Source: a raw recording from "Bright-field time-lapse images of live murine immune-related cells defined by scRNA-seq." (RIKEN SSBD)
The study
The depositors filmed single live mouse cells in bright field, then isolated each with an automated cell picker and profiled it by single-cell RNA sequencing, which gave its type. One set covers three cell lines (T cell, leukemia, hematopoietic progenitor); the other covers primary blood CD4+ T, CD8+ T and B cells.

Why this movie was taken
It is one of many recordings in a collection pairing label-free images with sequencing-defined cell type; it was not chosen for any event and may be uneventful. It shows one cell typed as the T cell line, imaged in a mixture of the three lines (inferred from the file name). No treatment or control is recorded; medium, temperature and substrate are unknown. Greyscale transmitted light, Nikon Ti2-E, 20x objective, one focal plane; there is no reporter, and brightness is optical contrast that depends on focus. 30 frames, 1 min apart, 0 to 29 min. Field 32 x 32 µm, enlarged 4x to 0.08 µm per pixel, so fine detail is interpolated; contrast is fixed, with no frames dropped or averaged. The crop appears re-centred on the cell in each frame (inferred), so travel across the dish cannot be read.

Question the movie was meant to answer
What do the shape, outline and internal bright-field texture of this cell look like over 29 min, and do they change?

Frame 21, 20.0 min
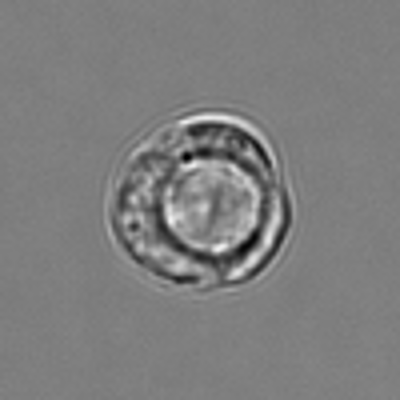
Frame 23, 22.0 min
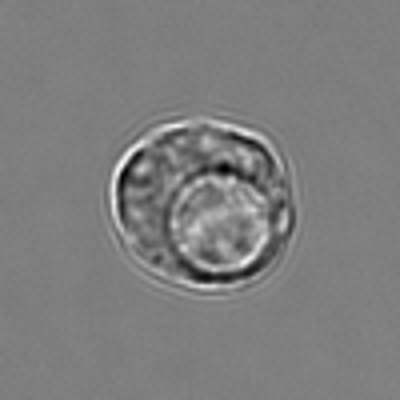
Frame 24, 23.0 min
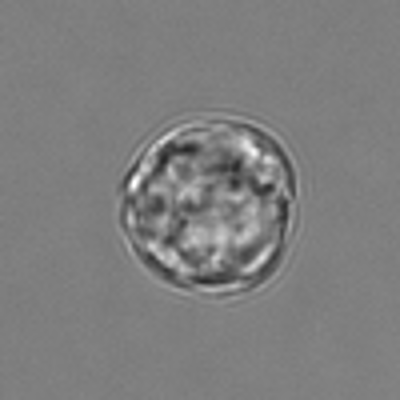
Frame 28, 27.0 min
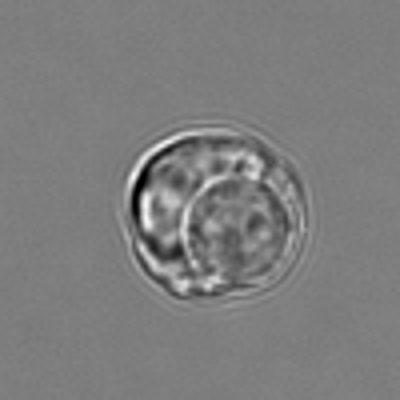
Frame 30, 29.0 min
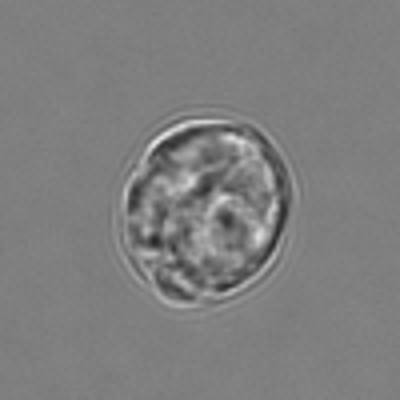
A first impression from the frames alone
A strongly rimmed round body disappears within one minute, and a similar-sized round body with opposite contrast appears three minutes later. Seen: through 22 min the body is bright inside a dark border, about 7.5-7.8 µm across. At 23 min its rim is all but lost, and at 24-25 min no rim stands out. By 26-28 min a body about 8.2 µm across is darker inside a thin bright line, while much of the cell's edge keeps its usual order (bright outside, dark inside). Inference: if both are one body, it crossed the focal plane. If they are two, a fluid vacuole left view or collapsed and exposed the nucleus. The larger diameter and thinner line favour two structures but do not prove it. Sudden loss of a vacuole this large in a resting T-line cell is not explained by the background.

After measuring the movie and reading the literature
A round body flips contrast, probably through focus
In one mouse T-line cell, a round body changed from bright to dark with about three unclear minutes between, more likely because one body moved through the microscope's focus than because a vacuole vanished, though no focus series or dye tests this.

What decides this question, a focus series or a DNA dye, does not exist for this cell. What follows is one cell of six filmed, and one flip.

Seen: until 22 min the cell holds a round body, bright inside a dark border. At 23-25 min no ring exceeds what texture gives in five other cells. At 27 and 28 min a round body is dark inside a thin bright line, just above that background (33 and 32 against a maximum of 28); the 26 min arc is visible only by eye. The order holds at native sampling, 11 of 11 frames before and 3 of 3 after, and there is no splice. So enlargement did not make it. A single focal plane could have: this is exactly what one plane through a moving transparent body can produce.

The first reader favoured two structures because the later one is larger with a thinner line. That reasoning fails. One simulated low-index sphere of 8.0 um looks smaller when bright and larger when dark, and nearly loses its rim between. The movie adds support: the rim weakened at 13-14 min with a larger diameter and then recovered; the outer edge shifted toward reversed order at the end (0.35 to 0.54 of outline); the body lies near the same place before and after; and two undeformed bodies of these sizes would not fit in the cell. Expelling such a vacuole should cost about 21% of volume; about 5% is estimated, from a focus-sensitive radius.

Several measurements go the other way. The early rim is 0.6-1.1 times the edge contrast, which in the model suits a watery or intermediate body more easily than a nucleus, and the later rim is weaker. Matching both phases implies roughly 2-3 um of axial movement of the body. Diameter rises steadily over the movie, and rim strength does not track edge contrast frame by frame.

I therefore hold one body at 0.78, but nucleus at only 0.5. Lower refractive index of nucleoplasm is published for two human lines (PMC7732746) and fits the sign, not the strength. Vacuole collapse stays possible. Whether the cell rolled, the body shifted or focus drifted is untested.

None of five other movies shows it, but they lie at another focus. The record reports nothing like it and the source paper was not found. The nearest opened paper (PMC2760782) already describes focus-dependent bright-field signal inside cells. Nothing biologically new is shown; the label 'artefact' is itself the likelier inference, not a proof.

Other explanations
1. Fluid vacuole emptied or collapsed, then the nucleus rounded up in its place (0.12). For: strong early rim suits a watery body; loss within 1 min; unequal rims. Against: expulsion should cut volume about 21%, mean edge radius fell 6.83 to 6.71 um, about 5% if spherical, though radius depends on focus and absorbed fluid would leave size unchanged; same place and size; earlier recovery of the rim.
2. Intact vacuole rolled out of view and nucleus rolled in (0.06). Against: two such bodies fit only if deformed.
3. One intact vacuole that passed through focus (about 0.25, part of the one-body 0.78). For: rim/edge ratio. Against: leaves the nucleus unaccounted for; dark spots in frames 27-29 look nucleolus-like (by eye, untested).
4. Stage or focus drift alone (about 0.2, part of the one-body reading). For: edge order drifts. Against: much of the edge keeps its order; no frame-to-frame link to edge contrast.
5. Mitotic envelope breakdown (0.02). Against: smooth round body again within 3-4 min.
6. Splice, display or interpolation artefact (0.02). Against: checks.

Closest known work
Nearest opened: PMC2760782 (passages): intensities inside cells vary as focus changes in bright-field stacks. Same: focus-dependent internal bright-field signal. Differs: macrophages, deliberate stacks, no rim reversal of a named body.
PMC7732746 (opened, passages): nucleoplasm has lower refractive index than cytoplasm, nucleoli higher. Same: a nucleus should have contrast opposite to the cell edge. Differs: tomography of HeLa and RPE cells.
PMC11520405 (opened, passages): motile immune cells go out of focus in label-free time-lapse. Differs: phase contrast in nanowells, no reversal.
PMC11542918 (opened, passages): giant single vacuoles in suspended epithelial cells after actin disruption; bears on the vacuole rival, differs in cell type and treatment.
PMC9630563 (not opened, search abstract): macropinosomes form and resolve in immune cells.
Left as new: only this one unexplained-by-record example; no new biology is shown.

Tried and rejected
Rim against outer-edge contrast, frames 1-23: rho 0.30, first differences 0.04; stage drift as sole cause not shown.
A bright disc persisting in frames 24-26 (core minus surround 19, 17, 12): rejected, since arbitrary discs in another T-line cell average 19.
First clipped search gave dark-in rings of about 9.3 um in frames 1-23: the outside of the dark halo, not a second body.
Weak bright-in order at frames 24-25 in native sampling: rejected, frame 30 gives the same size.
My earlier statement that 0.5-1 um of movement and a probable nucleus suffice was narrowed after a check: signs and diameters fit, contrast ratios fit a nucleus poorly. Index values and condenser aperture in the model are assumed.
Frame 30's small ring was not pursued.

